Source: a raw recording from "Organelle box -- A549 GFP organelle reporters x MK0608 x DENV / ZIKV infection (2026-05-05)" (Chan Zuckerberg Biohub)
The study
Live human lung adenocarcinoma cells (A549), each well with one GFP organelle marker and one mCherry virus reporter, are filmed in 3D on a spinning-disk confocal. Wells combine MK-0608, an inhibitor of viral genome replication, or its solvent DMSO with no infection or infection with dengue (DENV) or Zika virus.

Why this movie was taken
It is one of 16 fields of well C2, uninfected with DMSO, a vehicle control; uninfected cells with 30 uM MK-0608 (well C3) were filmed with the same marker. Top left: GFP-TOMM20, mitochondrial outer membrane. Top right: label-free phase, one plane. Bottom left: mCherry pAL40, a DENV infection sensor; from general knowledge, such sensors are anchored in the endoplasmic reticulum and move into the nucleus once cut by the viral protease. Bottom right: merge, GFP green, mCherry magenta. Four frames, at 0, 6, 12 and 18 h after the first; 0.353 µm per pixel. Cells can move, divide or detach unseen between frames. GFP is a maximum projection that may miss part of the cells' depth. Contrast is fixed, gamma 0.7, and the brightest parts can saturate; bleaching, drift and focus are uncorrected. Fields may overlap.

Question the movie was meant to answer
Without virus or drug, how do the mitochondria, the sensor signal and the cells look over 18 h, and does anything change?

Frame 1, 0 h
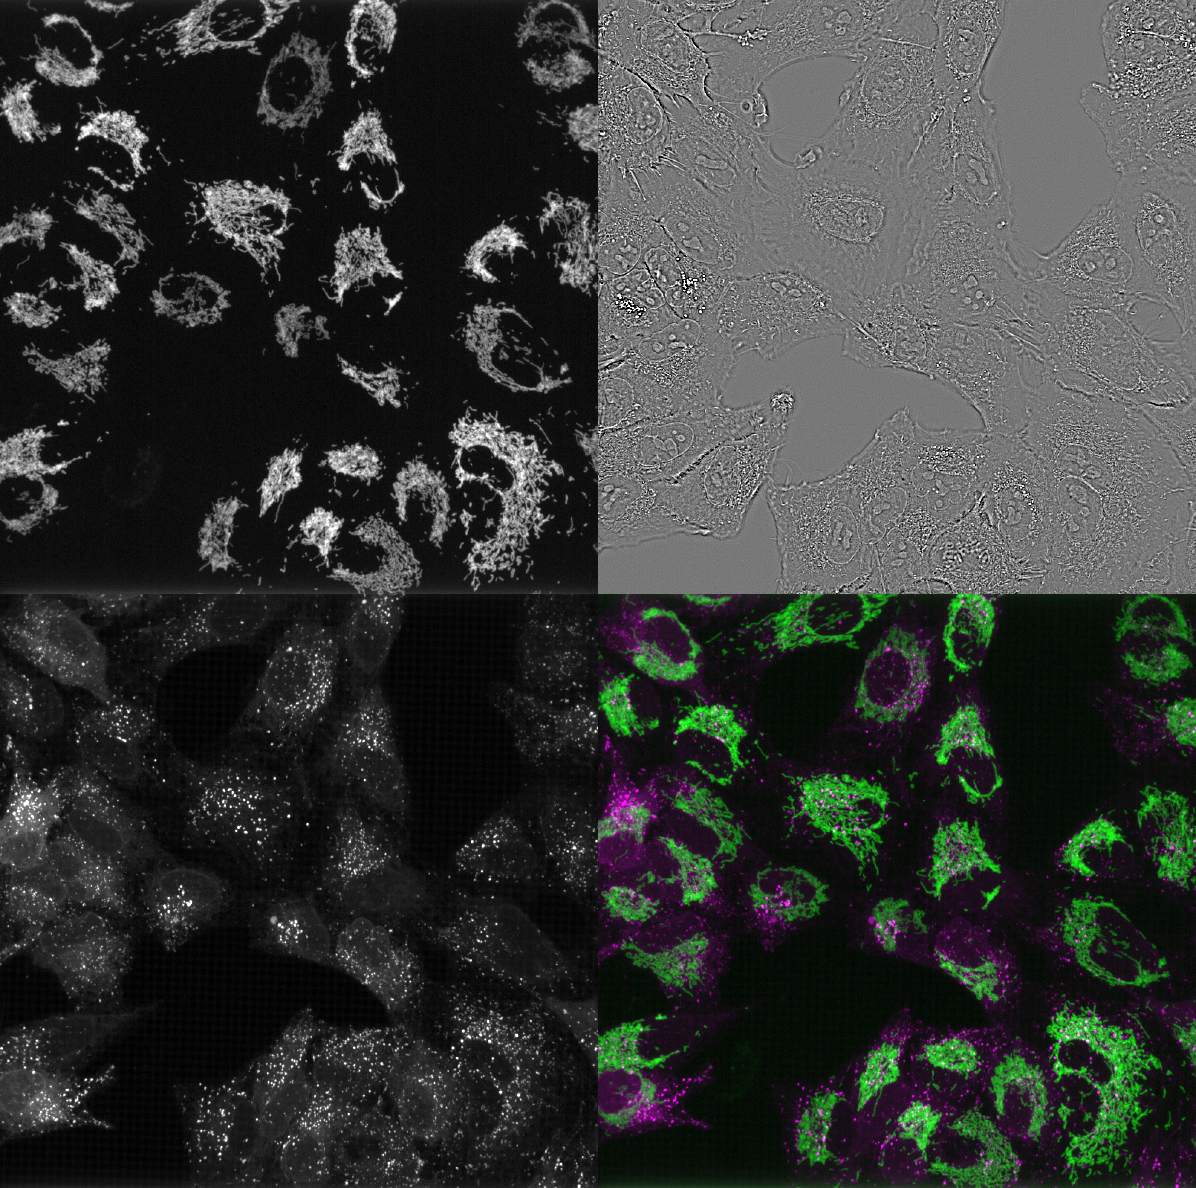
These A549 lung epithelial cells carry GFP-TOMM20, part of the import machinery in the mitochondrial outer membrane, so it outlines a network that constantly fuses, divides and moves along microtubules. Their mCherry sensor should stay in the cytoplasm, probably held at the ER, unless a dengue protease cuts it and frees it to enter the nucleus. With neither virus nor drug, this well tests how much both readouts drift through ordinary growth, crowding and migration.

At the start, the cells are spread in a sheet with open gaps, and most have intact nuclei with clear nucleoli in phase. One cell near the lower edge is probably entering mitosis: stubby, chromosome-like threads replace its nucleoli, no nuclear outline is visible, and a curved band of mitochondria lies beside them. Elsewhere mitochondria form dense tubular networks, often gathered in a crescent on one side of the nucleus, with short pieces scattered outward, a usual layout in adherent cells. The large cell at the right has two nuclei within one network. One cell beside the lower gap is barely visible in GFP and dark in the sensor although phase shows its body and nucleus, so it probably expresses little of either reporter rather than lacking mitochondria.

The sensor appears as a cytoplasmic haze with many bright puncta, and most nuclei do not stand out, which fits uncleaved sensor. The puncta are not an obvious ER pattern; they may be lysosomes retaining acid-stable mCherry, or aggregates, and no marker here distinguishes these.

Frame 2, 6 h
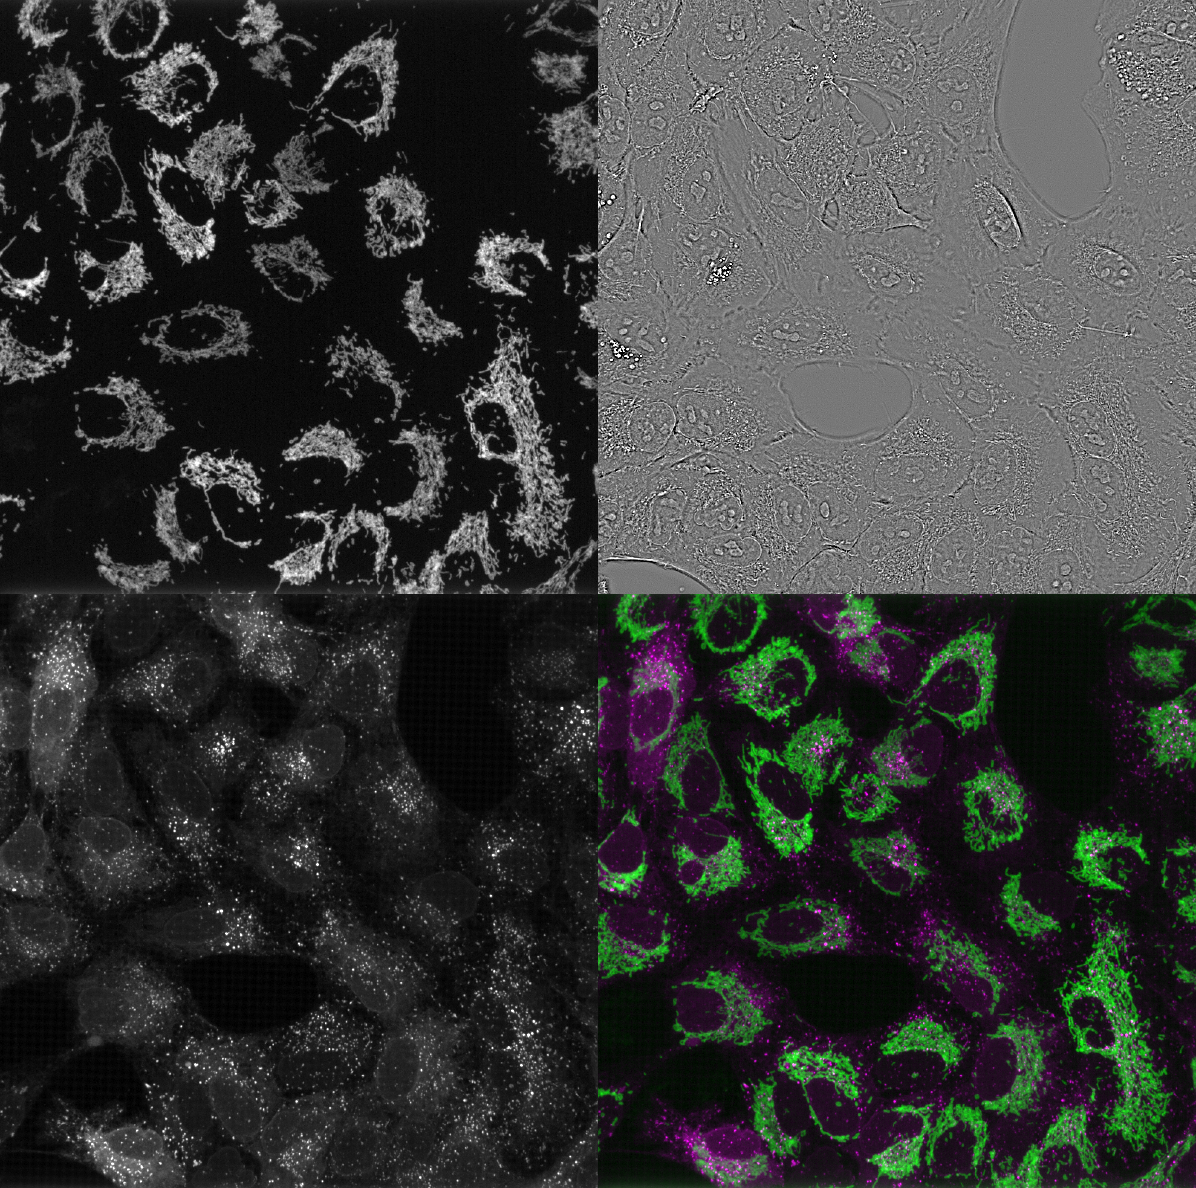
The A549 cells are behaving as a motile epithelium, spreading and migrating into free space, and cell-free area has roughly halved, from about 15% to 7% of the field. The upper gap has shrunk to a small remnant crossed by thin fibres, the one below centre is now an oval of about 800 µm², and the right-hand gap has narrowed. Lamellipodial spreading probably drives this, perhaps with some division, but no cell is clearly in mitosis in this frame and most cells cannot be traced across six hours.

Their mitochondria have been repositioned without obvious fragmentation or collapse: tubular networks still form crescents and rings around nuclei, and the large binucleate cell at the right now holds a long, stretched-out network.

The sensor remains mostly cytoplasmic and punctate. Its puncta cluster beside the nucleus in several cells, which is compatible with lysosomes but does not settle their identity. Some nuclei carry a smooth haze or faint rim, without the strong filling expected after cleavage, so this is probably baseline signal or light from overlying cytoplasm.

At the lower left, phase shows intact cells nearly dark in both reporters, with about three very faint mitochondrial networks where there was one at 0 h, supporting uneven expression.

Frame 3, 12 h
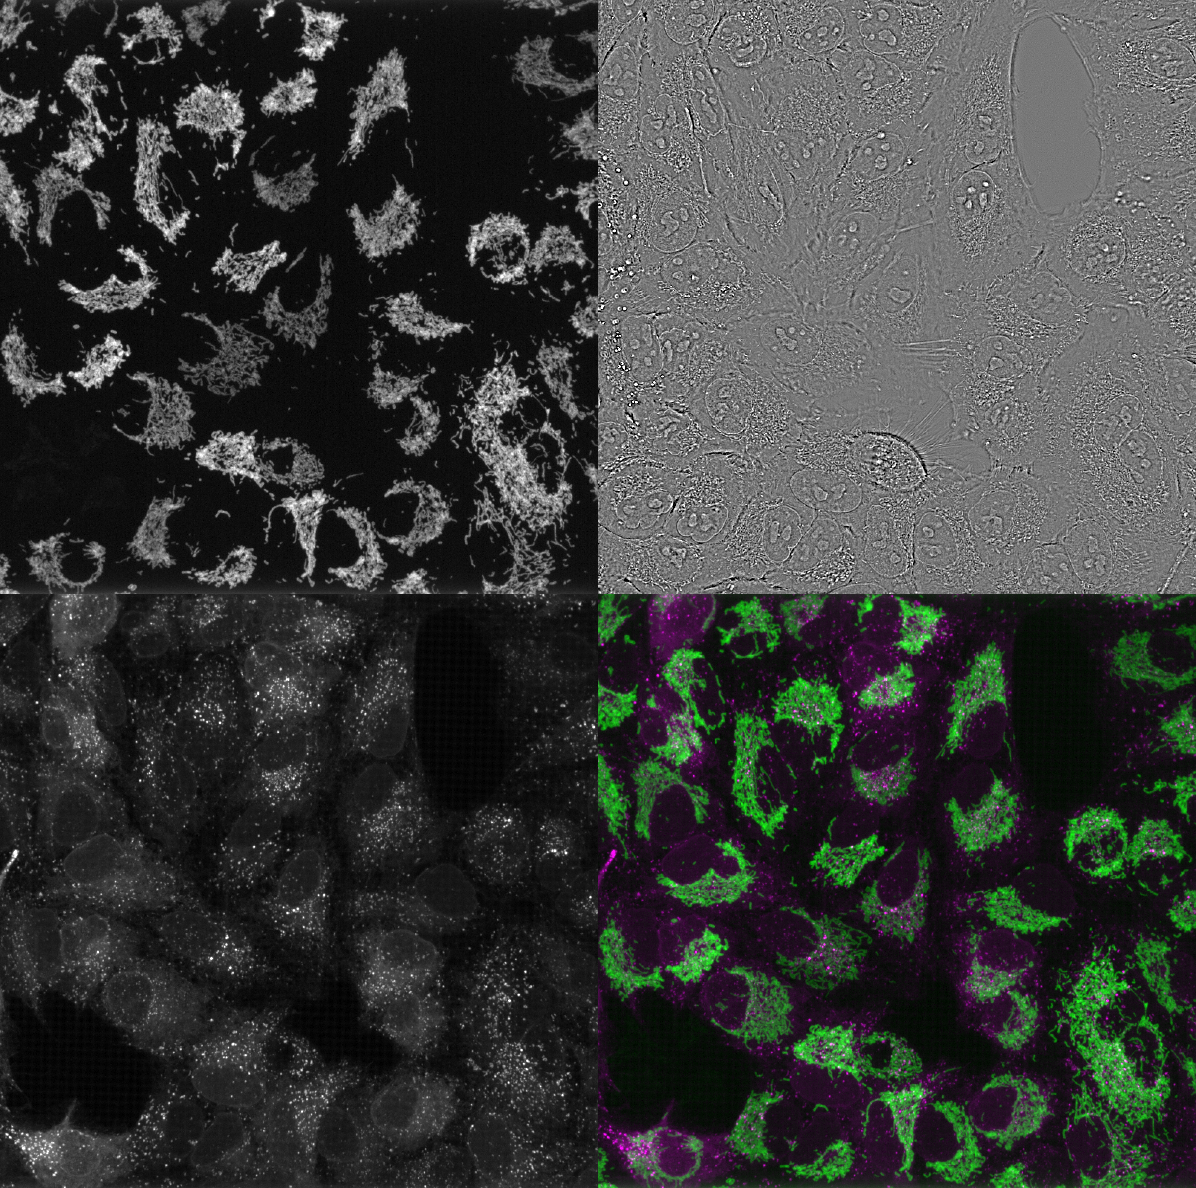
The A549 cells continue to spread into the remaining free space, now about 3% of the field. The oval gap below centre is no longer open in phase, the last of the upper gap and the small lower-left opening have closed, and the right-hand gap is narrower and now sealed at its top. Where the oval gap was, phase shows a smooth, thin sheet, probably flat lamella. It is nearly free of both reporters, as expected if mitochondria and puncta stay in the thicker cell body.

A compact cell beside it is very probably in mitosis. It has a sharp, rounded edge with fine fibres fanning from it, like the retraction fibres that keep dividing cells anchored as their margins withdraw (PMC9106588). Its centre holds condensed, chromosome-like bodies without a nuclear outline; mitochondria surround this zone, and the sensor haze is excluded from it. So the sheet is filling by division as well as spreading.

Elsewhere mitochondria stay tubular, mostly in one-sided crescents, with no general fragmentation, so the networks appear to be carried and reshaped as cells move.

The sensor remains cytoplasmic and punctate. One brighter cell near the upper left has haze across its nuclear region, probably high expression or overlying cytoplasm, since no viral protease is present.

The lower-left cells remain nearly dark in both reporters despite intact nuclei, now with about four faint networks.

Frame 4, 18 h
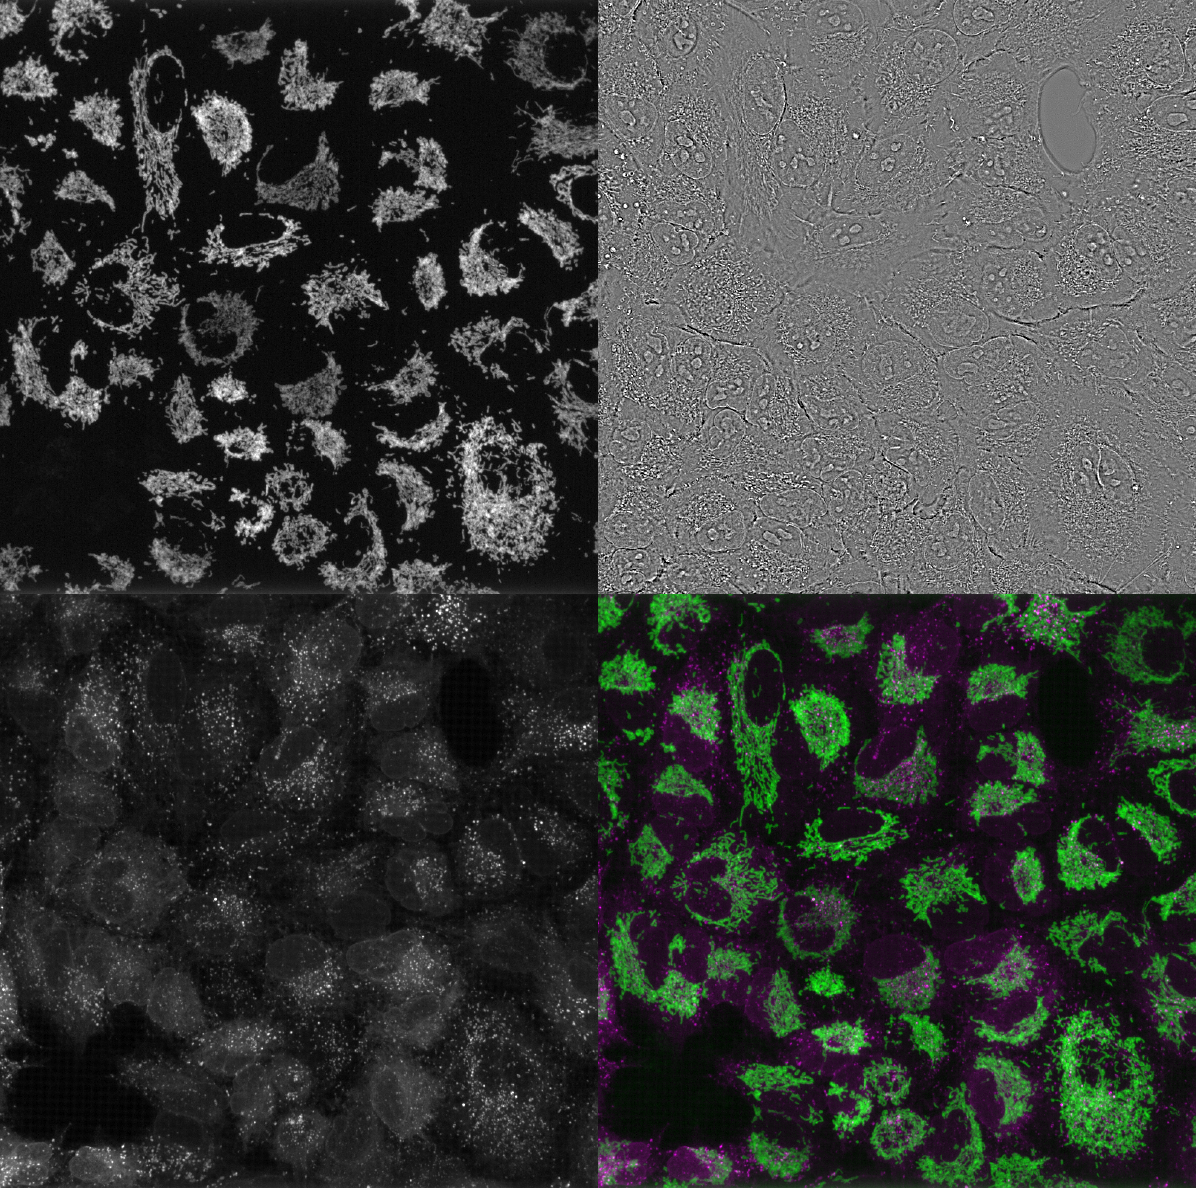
The A549 sheet is now almost confluent. Its last clear opening, at the upper right, has shrunk from about 1,400 to 400 µm², with a smooth rim, probably as surrounding cells spread or crawl inward. Cell bodies with mitochondria and sensor now occupy much of the thin, reporter-poor lamella below centre.

The probable mitotic cell with retraction fibres is gone. Near its place two small, rounded mitochondrial networks of similar size lie side by side, each with a cluster of sensor puncta; they are probably its daughters, although the split itself fell between frames. Other small masses nearby could be daughters or crowded neighbours. Mitochondria remain mostly tubular, in crescents or rings. The large binucleate cell at the right has gathered its network into a compact mass around its nuclei, without a rise in detached short pieces, so this is a change of cell shape and not fragmentation.

The sensor stays punctate, though its puncta are dimmer than at the start, with haze over some nuclei that does not become widespread strong nuclear filling. This sets the uninfected baseline: cells rearrange and divide without virus, while a patch of lower-left cells stays nearly dark in both reporters.

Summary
These uninfected A549 cells form an epithelial sheet that fills free space by spreading, crawling and division. Cell-free area falls from about 15% of the field at 0 h to 7% at 6 h, 3% at 12 h and 1% at 18 h. By 6 h the upper gap is a small remnant and the one below centre an oval. By 12 h a thin, reporter-poor sheet, probably lamella, covers that oval, and by 18 h cell bodies occupy much of it. Probable mitotic cells appear at 0 h, with condensed threads and no nuclear outline, and at 12 h, rounded with retraction fibres; two similar small networks near the second at 18 h are probably its daughters.

GFP-TOMM20 marks mitochondria that fuse, divide and move along microtubules in mammalian cells generally. Here they stay mostly tubular, in crescents or rings around nuclei, and their arrangement changes as cells move and crowd. One large binucleate cell at the right, probably the same throughout, has a stretched network at 6 h and a compact one at 18 h.

Without viral protease, the sensor should stay tethered outside the nucleus, as in a related ER-anchored reporter (PMC9640912). It remains cytoplasmic and punctate, with faint nuclear haze or rims but no widespread strong nuclear filling.

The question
The movie answers this partly. Mitochondria keep tubular, perinuclear networks in all four frames, with no general fragmentation or collapse, and GFP does not dim. The sensor shows no broad shift into nuclei: haze over nuclei relative to their surroundings stays level. Its puncta lose a little over a third of their contrast by 18 h, while the haze between them does not fall. Five other uninfected fields, three with DMSO and two with MK-0608, show a similar loss, so it is not peculiar to this field; bleaching, focus or turnover could cause it. The cells change most, going from a gapped sheet to near confluence, with more and smaller mitochondrial masses; the other DMSO fields also gain masses.

Six-hour intervals prevent tracking most cells or following fusion, fission and mitosis. Without an untreated well, it cannot show whether DMSO itself has an effect, and one field cannot show what MK-0608 does.

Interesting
1. Adjacent lower-left cells stay nearly dark in both reporters despite intact nuclei, with one faint mitochondrial network at 0 h, about three at 6 h and four or more later. They could be a growing clone that silenced both transgenes, or dim cells gathering or entering from outside the field. I am confident they are dim, but unsure of the cause. MitoTracker staining, transgene PCR and sorting with regrowth would test this; such cells could be missed when scoring infection.

2. Sensor puncta are conspicuous without infection and often gather beside nuclei. They may be lysosomes retaining mCherry, which resists acid quenching (PMC3931630), or aggregates. I am confident of the puncta and their dimming, and unsure of their identity. LAMP1 co-labelling and lysosomal inhibition would help, while repeated short-interval imaging with varied exposure would show whether their dimming is bleaching.

3. Mitochondrial masses rise from roughly thirty at 0 h to over forty at 18 h, and many are smaller. Probable mitotic cells at 0 and 12 h make division a likely contributor, while immigration and crowding may add to it. How much each adds is unknown. A nuclear marker filmed every 10 minutes would separate these and show how mitochondria are shared between daughters.

